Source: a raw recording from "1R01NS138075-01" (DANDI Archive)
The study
The authors imaged calcium activity of anterior cingulate cortex neurons, and recorded behaviour, in mice during five days of mirror exposure, asking which circuit mechanisms underlie mirror-induced self-directed behaviour.

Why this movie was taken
It is one of several recordings in the collection: deposited session 5 of mouse03, a freely moving adult C57BL/6J mouse with a head-mounted Inscopix nVista one-photon miniature microscope. GCaMP6f brightens as calcium rises in active neurons. Left panel: fluorescence at one fixed contrast. Right panel: the same field after light smoothing, with diffuse background and each pixel's median in this clip subtracted, so steady signal is removed. The clip lasts 59.45 s (171 frames, about 0.35 s apart, each averaging 7 raw frames taken at about 20 Hz), from 35 min into a 40 min recording. Averaging blurs faster changes. No motion or bleaching correction was applied, so tissue shifts can also appear in the right panel. Scale is not recorded; the picture may be rotated or mirrored. Behaviour is not shown, and the file does not mark when the mouse faced the mirror. The excerpt was not chosen for its content and may be uneventful.

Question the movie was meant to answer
What calcium activity do anterior cingulate neurons show during a mirror-exposure session, where in the field, and when?

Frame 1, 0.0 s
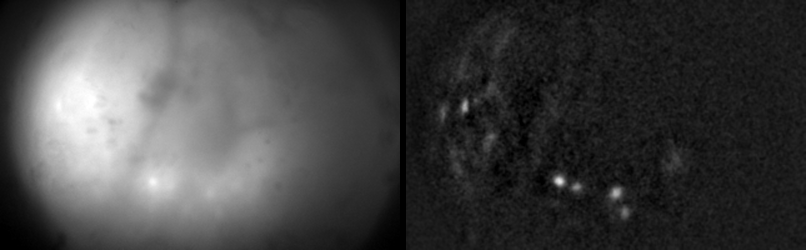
The anterior cingulate cortex is a midline frontal area whose pyramidal cells and interneurons are linked with other cortical areas, thalamus and amygdala. In other work it has been tied to attention, affect and action monitoring. When one of its neurons fires, voltage-gated channels admit calcium, which binds GCaMP6f and brightens the cell; pumps and exchangers then clear it, so a short burst fades over roughly a second and sustained firing holds the signal up. The session asks which cells become active around mirror exposure, but without behaviour this clip can show only when and where they do.

At this moment activity is sparse. Four compact, roughly soma-sized spots stand above their own clip medians in a loose chain through the brighter tissue beyond the lower end of the dark, probably vascular, line, so these are probably neurons already carrying raised calcium. Their onsets precede the clip. A fainter, broader patch farther along is probably an out-of-focus cell or blurred neuropil. Across the vessel, in the brightest tissue, an elongated spot may be another active cell, but the streaks around it could equally come from tissue shift. Most of the field stays near baseline, while the steady glow comes largely from out-of-focus indicator and tissue background.

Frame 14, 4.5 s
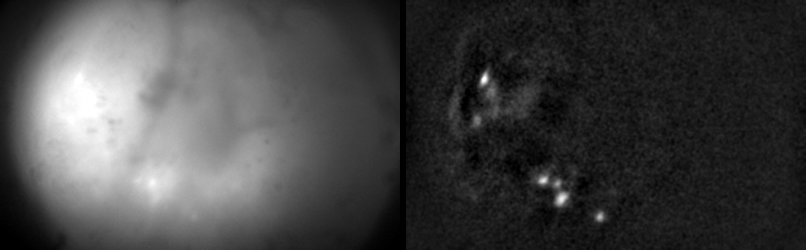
Over these few seconds activity passes from one small set of neurons to another, with no wave or field-wide burst. Across the vessel, the uncertain spot rounds up and peaks near 1.4 s, then is gone by about 3 s, which fits a calcium transient in a real cell better than tissue shift. A second probable neuron nearby takes over from about 3.1 s, and holds its place while bright.

In the chain below, the brightest cell climbs to 1.4–2.1 s and then dims, so its calcium is probably being cleared as firing wanes. The faint spot next to it is lost within 0.7 s, but the pair farther along decays over about 3 s, slower than a single brief burst would suggest, perhaps because spiking tapered off gradually. A new cell lights near that pair's position by 3.8 s, and two more join next to the fading bright cell by 4.5 s. Because neighbours rise and fall separately, shared motion cannot explain these spots, though it could produce the arcs and haze across the vessel.

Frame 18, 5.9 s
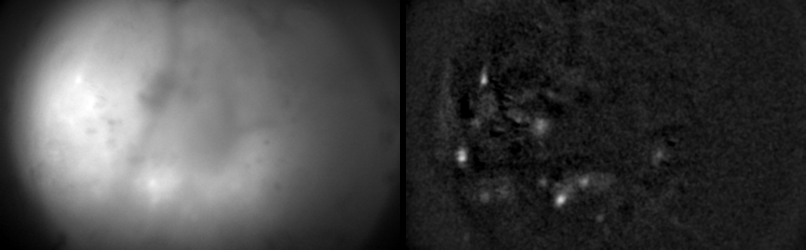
Active neurons keep changing over, now with more of the newcomers across the vessel from the chain. In the chain, the brightest cell peaks near 4.9 s and then fades over the next second, while its two dimmer neighbours and the cell farther along also decline. Firing in this group is probably easing as pumps and exchangers clear the calcium. The long-lit neuron across the vessel dims too, while another near the edge of that tissue rises from about 5.2 s and stays bright, probably through continued spiking or the indicator's slow decay.

A broader spot grows beside the vessel from 5.2 to 5.9 s, perhaps a deeper, defocused cell, and a small one emerges near the chain within a diffuse band that could be neuropil. These are less secure, because paired light and dark streaks along the vessel from 5.2 s suggest that the tissue is shifting. The cells' opposite time courses still favour separate activity, without showing that one drives the next.

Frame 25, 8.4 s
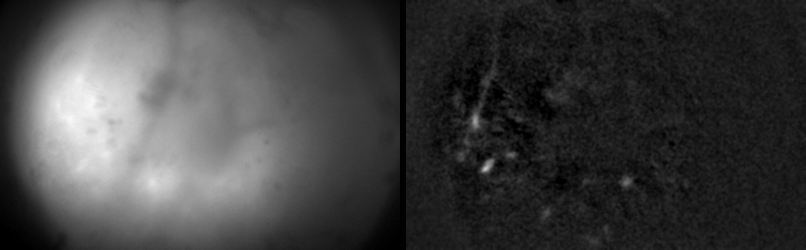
Activity hands over again to a new set of neurons. The edge cell across the vessel, its long-lit neighbour and the chain's brightest cell all fade by about 7.7 s, so their firing has probably eased and calcium is being cleared. Between 6.6 and 7.0 s two close neighbours across the vessel switch on, the stronger one bright enough at 7.7 s to show in raw fluorescence, then both decline. This fits a short burst of spikes; their shared timing could reflect common input, but one coincidence cannot show it. A cell farther along the chain begins at about 6.6 s and follows a similar course.

A thin line emerges at 8.0 s, and by 8.4 s it runs into a bright spot. This is probably a neuron with calcium raised in both soma and a dendrite lying in the focal plane, although a small shifted vessel edge could look similar. Motion streaks peak near 6.3 s and then ease, while the new bright cells appear afterwards, which favours real activity.

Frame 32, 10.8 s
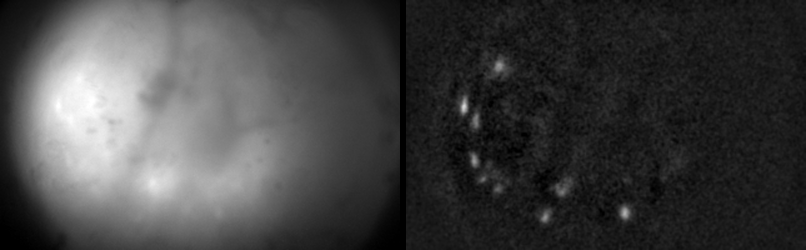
The dendrite-bearing neuron completes much of its transient while activity spreads to other cells. Its soma peaks near 9.1 s and is still raised at 10.8 s, but the process fades from 9.8 s and is barely detectable by 10.5 s, near a third of its own peak when the soma is still about half of its peak. That fits a thin dendrite, probably apical, clearing calcium faster than the bulkier soma through its larger surface-to-volume ratio; in visual cortex, too, somatic transients are slower than dendritic ones (PMC6974354). The small tissue shift here is too weak to draw such a line, which weakens the vessel-edge alternative.

Nearby, the burst cell from the previous interval fades as its neighbour rises from 8.7 s, peaks around 9.4–9.8 s and declines. Beside the dendrite-bearing soma a cell appears abruptly at 10.5 s, at the site lit at 1.4 s, so probably the same neuron firing again; another sharpens from haze at 10.8 s.

In the chain, one cell brightens by 9.1 s and holds, and another appears at 10.1 s with a broad, brief band, perhaps defocused dendrites or neuropil. A further cell rises from 10.5 s as an earlier neighbour fades. About ten probable neurons are now raised together, more than before, but their staggered onsets argue against one synchronous burst.

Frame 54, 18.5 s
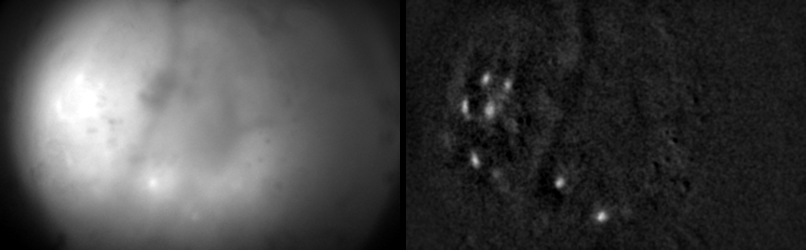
Activity concentrates for several seconds in a few neurons across the vessel, then spreads to a new set. The lower of these cells, already active at 9–10 s, peaks near 12.6 s, falls by nearly half by 14.3–14.7 s, then climbs to an equal or stronger peak near 15.4 s before dimming gradually to 18.5 s. It shows even in raw fluorescence, and its two peaks point to two bouts of spiking, calcium being partly cleared between them, rather than one held burst.

Nearer the edge, a soma peaks around 13.3 s with a thin process attached, probably another neuron whose dendrite carries raised calcium. From 14.0 s a second bright spot abuts it, dominating by 14.7 s, while a process lies slightly to one side. The lower cell has not moved, so a second, touching neuron is likelier than tissue shift. Both then fade unequally, the process is lost by 16.1 s, and the first soma flares again in its own place at 17.5 s, which supports two cells.

The chain is mostly quiet meanwhile, its inner cell staying below its own median until about 16.5 s, but two of its cells are bright by 18.5 s, when a small cluster also lights across the vessel. Broad patches near 13.3 s may be defocused cells; later bands along the vessel suggest tissue shift.

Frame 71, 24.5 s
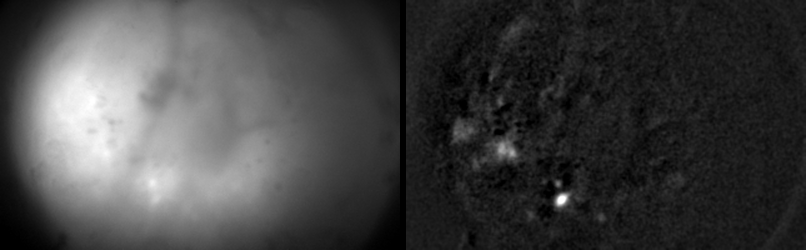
The cluster across the vessel gives way to a succession of strong, staggered transients in single neurons. The elongated cell below the cluster, the same one that fired twice between 12 and 17 s, flares again from 19.9 to 20.6 s, bright enough to show in raw fluorescence, then fades over about 4 s. A gradual decline like this suggests tapering spikes as well as calcium clearance. One cell inside the cluster peaks near 21.7 s beside a dimmer neighbour while the others wane. A cell nearer the chain strengthens from 21.3 to 23.4 s, a slow climb that probably reflects repeated spikes adding calcium faster than it is removed.

In the chain, the inner cell dims after 19.2 s and brightens again to a second peak near 23.1 s, suggesting two bouts of firing. By 24.5 s a much brighter spot lies just beyond it. The inner cell remains faintly in place and a farther chain cell has not moved, so this is probably a separate neuron switching on. The broad patches across the vessel at 24.5 s are less secure, because tissue shift or defocus could have blurred them.

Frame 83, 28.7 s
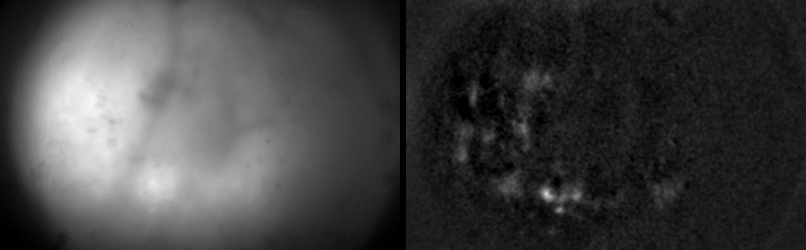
Firing spreads across several neurons beyond the vessel, then wanes. The patches left uncertain at 24.5 s resolve into compact spots by 25.2 s, so at least some were probably real cells, though a focus change may have contributed to the sharpening. The strongest peaks at 25.2 s and fades over about 2 s, while a neighbour nearer the vessel appears only by 25.9 s. Such overlapping but unequal transients suggest loosely coincident firing, perhaps from common input, rather than one synchronous burst.

At the far end of the bright tissue, a diffuse patch gives way by 26.6 s to a bright soma with a thin process, probably a dendrite. The process is lost first as the soma dims, as in the earlier dendrite-bearing cell.

In the chain, the bright neuron declines by 26.6 s. A small spot just below it brightens at 27.3 s while the far soma stays in place, favouring another cell; an inner neighbour strengthens by 28.7 s. Streaks and rings near the vessel from 27.3 s are probably tissue shift, making late changes there insecure.

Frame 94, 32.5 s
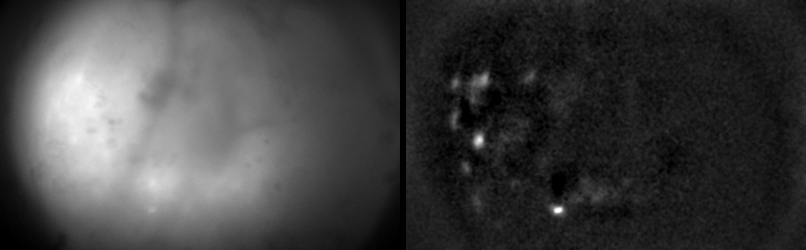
A brief, broad overlap of activity collapses into a lull, then firing restarts in two strongly active neurons. At 29.4 s about a dozen spots are raised at once, the most so far: several chain cells, a far-end group and small spots across the vessel. Their unequal brightness and separate onsets since 28.7 s suggest loosely overlapping transients rather than one volley, and most fade by 30.8 s, so firing has probably eased and calcium is being cleared. A neuron near the upper vessel and an elongated one toward the edge outlast them before slowly dimming; the field barely shifts here, so both are probably cells.

By 31.8 s the small cell below the chain, active earlier and nearly lost by 30.8 s, lights again in the same place. At 32.5 s it is bright enough to show in raw fluorescence, probably from a second, stronger burst. A neuron across the vessel rises just as steeply, from faint to bright within 0.7 s without moving. Their near-coincident onsets may be chance or common input.

The dark patch in the chain lies at the inner cell lit at 0–5 s and 17–24 s. It is probably this often-active neuron between bouts, below a median raised by its own transients; dark spots beside the elongated cell probably have the same origin.

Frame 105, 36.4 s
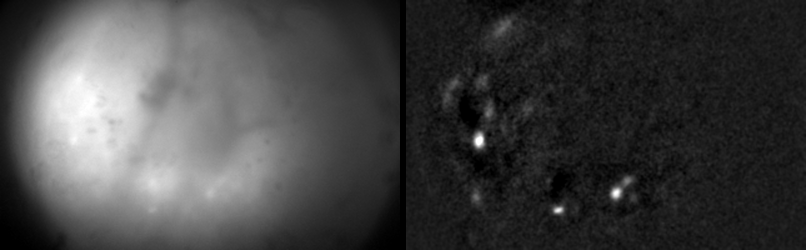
Activity settles into a few strongly active neurons that brighten in bouts or hand over their signals. The small cell below the chain keeps gaining calcium for about 2 s, peaking near 34 s, then falls to about half by 36.0 s. A climb that long outlasts a single short burst, so it probably kept spiking before clearance took over. The neuron across the vessel dips at 33.2 s, recovers, and strengthens in steps to a peak near 36.0 s without moving. The field is almost still during the dip, so renewed bouts of firing are the likeliest cause.

At the far end of the chain, one cell lights by 33.2 s and peaks around 33.9–34.3 s. Its touching inner neighbour, faint at first, overtakes it by 35.0 s as the first fades in place. Because both are visible together, these are probably two neurons firing in succession, not one displaced cell; the order does not show that one drives the other.

The chain's dark patch stays put, as expected if the often-active neuron there is still between bouts. The broad patches across the vessel remain insecure, because they could be defocused cells.

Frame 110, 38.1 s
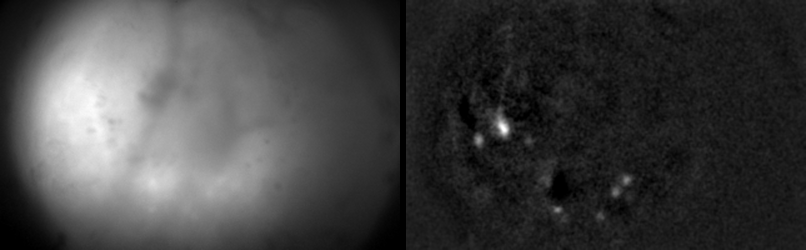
Firing hands over to a pyramidal-looking neuron across the vessel. Its elongated soma emerges at 36.7 s, brightens steeply to a peak near 37.8 s and is only slightly dimmer at 38.1 s, suggesting a burst of several spikes. The soma tapers into a long, thin process, faint from 37.1 s and clearest at 37.8 s. This is probably an apical dendrite with raised calcium, perhaps from back-propagating spikes or local input; these frames are too slow to tell which. Fine ripples beside it at 37.1–37.4 s suggest movement, but soma and process are sharpest after they ease, favouring real activity.

The long-active neighbour fades in place, so the newcomer is a separate cell, and its firing has probably eased. In the chain, the small lower cell dims and the far inner cell falls to about its partner's level. Another cell just below that pair brightens by 37.1 s, then declines. The chain's dark patch deepens slightly without moving: the cell there has now been quiet for about 10 s, and its resting fluorescence has sagged a little below its earlier quiet level, perhaps because residual calcium is still being cleared.

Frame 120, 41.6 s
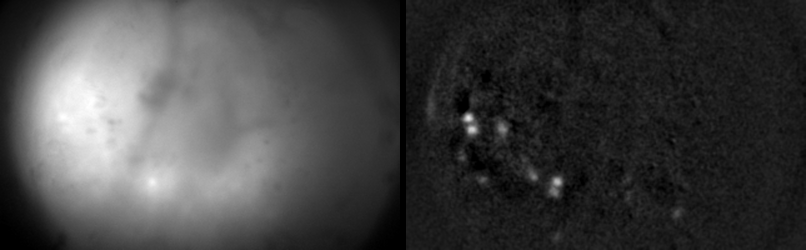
The inner chain cell switches back on after a long pause while the pyramidal-looking neuron slowly recovers. The chain's dark patch is still deep at 39.2 s, returns to about its median by 39.9 s, and by 40.6 s holds a bright cell that shows even in raw fluorescence. Its place matches the cell lit at 0–5 s and 17–24 s, so the patch was probably that neuron's quiet state. By 41.6 s two touching spots are clear, so the patch probably held two neurons; the upper dims after 40.9 s while the lower stays raised.

The pyramidal-looking cell loses its process by 38.8 s, when its soma still holds about 60% of its peak, and the soma then fades over more than 3 s, perhaps because tapering spikes prolong calcium clearance. The far chain pair and small lower cell also fade by about 39.9 s.

Near the edge across the vessel, one cell lights at 40.9 s and holds its place as a second joins by 41.6 s, favouring two neurons over one displaced cell. The first is where the touching neuron fired at 14–18 s, so it is probably the same cell. Nearby arcs suggest tissue shift, but cannot easily explain both compact spots.

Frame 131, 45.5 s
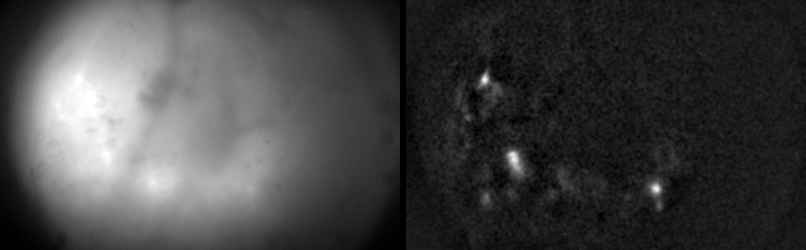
Firing passes from the edge pair to a strongly active neuron closer to the vessel, which probably fires in more than one bout. That neuron is indistinct in a haze at 42.3 s but bright by 43.0 s, even in raw fluorescence, so it probably fired a burst. It dims by 44.1 s, then brightens again as a second lobe extends beside it by 45.5 s. Because the original spot stays put, a touching neuron or filled process is likelier than displacement, although streaks at 44.8 s make that frame insecure.

Of the edge pair, the lower cell fades by 43.0 s while the upper declines more slowly. Farther up, an elongated cell peaks near 43.4 s and trails a curved process, perhaps a dendrite, at 44.1 s. By 45.5 s a sharper soma with a thin process lights slightly apart, probably a different neuron.

The recently reactivated chain pair falls back toward its usual level by 43.0 s. Farther along, one cell rises from 43.0 s and is strongest at 45.5 s, probably through renewed spiking, though sharper focus may contribute.

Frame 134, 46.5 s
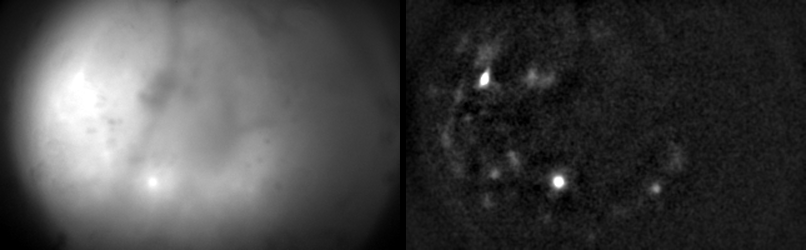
Firing shifts to two strongly active neurons as the two-lobed one falls silent. At the chain's inner end, in tissue that always glows in the raw fluorescence, a cell goes from faint haze at 45.5 s to a compact, very bright soma by 46.5 s, conspicuous even in raw signal. That steep climb probably reflects a high-rate burst, with calcium entering faster than it is cleared.

Across the vessel, the sharp soma with a short, tapering process keeps brightening in place, so it is probably still spiking, and the process is probably a proximal dendrite. The two-lobed signal fades to a trace within about 1 s. Both lobes decline together, which fits soma plus process, but two co-active cells would look similar. The far chain cell dims too, so its firing has probably eased.

Broad patches strengthening toward the vessel from 46.2 s may be defocused cells, but arcs near the tissue edge suggest movement, leaving them insecure.

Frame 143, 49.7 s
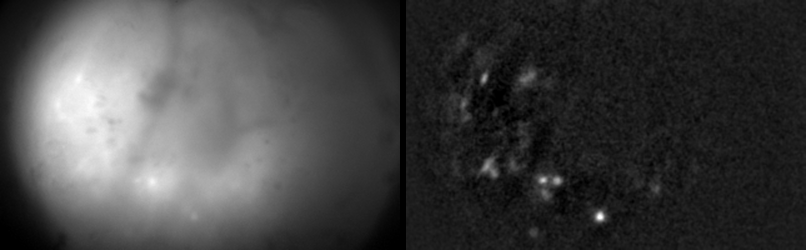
Firing passes from the two dominant neurons to their neighbours. The inner chain cell stays near its peak to 47.9 s, then fades to near its median by about 50 s, so its burst was probably prolonged before calcium was cleared. A touching neighbour nearer the vessel lights by 47.6 s and matches it by 49.7 s. Both stay visible in place, so they are separate cells. Lower in the chain, a cell lit earlier at 3.8, 18.5 and 37.1 s rises by 47.6 s, peaks near 49.0 s, shows in raw fluorescence and remains bright, suggesting a stronger, sustained bout.

Across the vessel, the sharp soma fades in place. Below it, one spot rises from 46.9 s; by 48.3 s a brighter body with a long, thin process adjoins it. The two occupy the sites of the touching pair active at 13–18 s, so probably the same two neurons, one showing its dendrite, are firing close together again. All of this fades by 49.7 s, weakening the case for a fixed structure merely shifted into view.

A compact cluster appears nearer the chain at 49.0 s and persists. One of its spots coincides with the burst cell of 7.7 s and the field shifts little, so it is probably several co-active cells.

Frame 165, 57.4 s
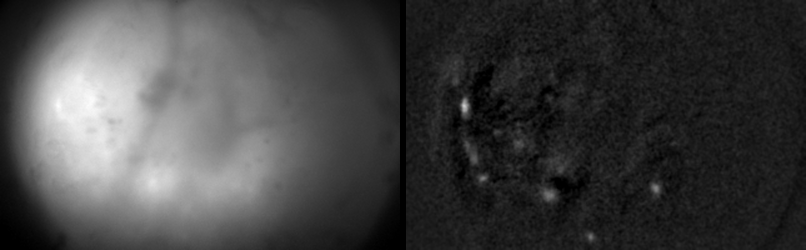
Firing passes through two neighbouring neurons across the vessel, lulls there, then returns. By 51.1 s a teardrop-shaped soma with a long, thin process is bright enough to show in raw fluorescence, probably a pyramidal cell and its dendrite, and probably the process-bearing neuron of 13.3 and 48.3 s, whose site it shares; both soma and process have dimmed by 52.1 s. At 53.5 s a rounder cell, its touching partner, glows just below it, while a newly active cell nearer the chain holds its place, so a second neuron is likelier than tissue shift. It is nearly gone by 54.9 s. From 56.3 s the teardrop cell lights again, and at 56.7 s it is as bright as before with its long process clear. By 57.4 s the soma has dimmed and the process is lost first, again suggesting faster clearance, or an earlier loss of detectability, in the thin dendrite. An elongated cell below it also returns by 56.7 s.

In the chain, the inner group and the lower cell fade by 53.5 s. The far cell peaks near 55.3 s and dims by 57.4 s, while an inner cell brightens again around 55.6 s. The dark patch beside it stays put, probably the often-active inner cell between bouts. Ripples across the vessel at 56.0 s suggest movement, but cannot explain these separate time courses.

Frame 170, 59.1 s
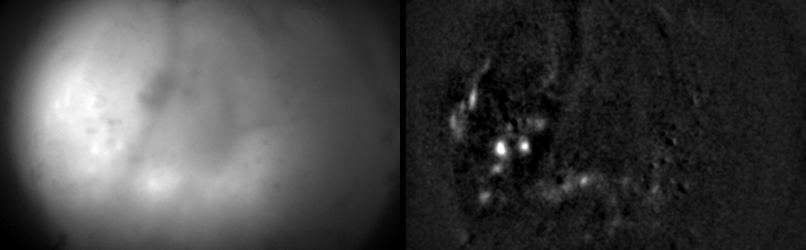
Firing shifts from the teardrop cell to two neurons nearer the vessel in the tissue across from the chain. The teardrop site, still lit from its last bout, brightens once more to a rounder peak near 57.7 s without its process and has halved by 58.4 s; this is either renewed spiking or an overlapping neighbour. The elongated cell below is almost lost by 58.1 s. The first new neuron emerges at 58.4 s and climbs steeply to 59.1 s, when it shows even in raw fluorescence, probably through a burst still adding calcium faster than it is cleared. Its neighbour follows about one frame later. The same two sites lit at 24.5–26.6 s, again with this one leading, so the pair probably fires close together repeatedly. Common input could explain this, but the order does not show that one drives the other.

In the chain, the far cell and a small low spot fade. The dark patch stays below its median while compact spots light around it, so its own cell has probably not resumed firing. Paired light and dark specks near the far chain from 58.4 s, and streaks along the vessel, suggest movement, so these spots and the thin processes near the edge are insecure. Movement cannot easily explain the two new somata, which brighten in place.

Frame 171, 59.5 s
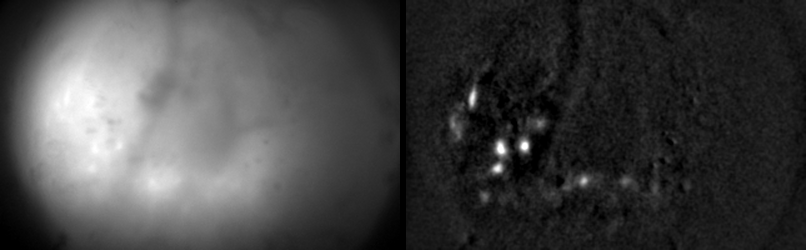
The active group across the vessel gains a third neuron as the clip ends. Just below the first of the two bright somata, a cell that was faint at 59.1 s brightens steeply in place within one frame, probably because a burst is admitting calcium faster than it is cleared. The first soma holds about level, so its calcium entry and clearance are probably near balance, while its partner strengthens. These unequal changes, with no shared displacement, favour three separately active cells over tissue movement; common input remains only a possibility.

Toward the edge, the elongated cell also brightens while the thin line above it fades, so the body is now more convincing as a neuron than the line is as its dendrite.

In the chain, one cell stays lit and another farther along emerges, but the haze beside the dark patch fades and the patch persists, so the inner cell is probably still between bouts. The clip ends before these transients decay.

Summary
Anterior cingulate neurons fire in brief bouts. Spikes admit calcium, GCaMP6f brightens, and pumps and exchangers clear the calcium. Here a small, changing set of neurons carries raised calcium, with no wave or field-wide burst. Four chain cells are lit at 0.0 s, and about ten probable neurons by 10.8 s. Activity then concentrates in a few cells: one across the vessel fires in separate bouts peaking near 12.6, 15.4 and 20.6 s, and strong transients follow in others to about 25 s. About a dozen spots overlap at 29.4 s. After a lull near 31 s, the small cell below the chain peaks near 34 s and a neuron across the vessel steps up to 36 s. A pyramidal-looking cell then lights its soma and a probable apical dendrite, peaking near 37.8 s. The inner chain cell, silent from about 27 to 39 s, relights at 40.6 s and again very brightly at 46.5 s, fading by about 50 s. A teardrop cell with a dendrite is active near 51 s and again at 56.3–58 s, and three neighbouring somata are bright at 59.5 s. Many sites relight in place, so the same cells probably take part repeatedly; the teardrop site was also lit at 13.3, 17.5 and 48.3 s.

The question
Partly answered. The movie shows sparse, staggered somatic transients, some in repeated bouts and a few with processes. They lie in the chain and across the vessel, while the dimmer remainder of the field shows almost none. The frames at 0.0, 10.8, 36.4, 46.5 and 59.5 s show the active set changing. The 36.4 and 46.5 s frames are strongest, because bright cells also show in raw fluorescence. Lateral image shift stays under a tenth of a soma's width, enough for the ripples and streaks across the vessel but not for the compact bright somata; focus changes cannot be excluded. Without behaviour or mirror timing, the clip cannot link any transient to mirror exposure or self-directed behaviour, and silent areas may simply lack indicator or focus.

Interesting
1. The dark patch at 36.4 s is the inner chain cell lit at 0.0 s and very bright at 46.5 s. This cell is clearly raised in about a third of the clip, and in about 45% of frames in two other clips of this mouse, so the patch is mostly its quiet state below a median raised by its own transients. Its raw fluorescence also sags slightly below its other quiet levels late in the pause. Confidence is good that it is a pause, low that inhibition or lost drive imposed it. Motion-corrected traces with a fixed baseline, then interneuron silencing, could test this.

2. Several probable dendrites light with their somata but fade first (about 9.8–10.5, 38.8 and 57.4 s). In the first two, scaled to each peak, the process falls to roughly a fifth to a third while the soma still holds about half or more. Faster clearance in thin processes could explain this, and in visual cortex somatic transients are slower than dendritic ones (PMC6974354), but a faint process is measured poorly. Confidence is low to moderate. Two-photon imaging of soma and dendrite, normalised to each peak, could separate these explanations.

3. Neighbours across the vessel brighten close together. The two somata of 58.4–59.5 s also lit at 24.5–26.6 s with the same one leading, and the touching pair near the edge was active together at 13–18 and 47–49 s. Common input is possible, but confidence is low: there are few events, and scattered light can mix nearby cells. Source extraction over the full session, with time-shuffled controls, could test for excess coincidence.

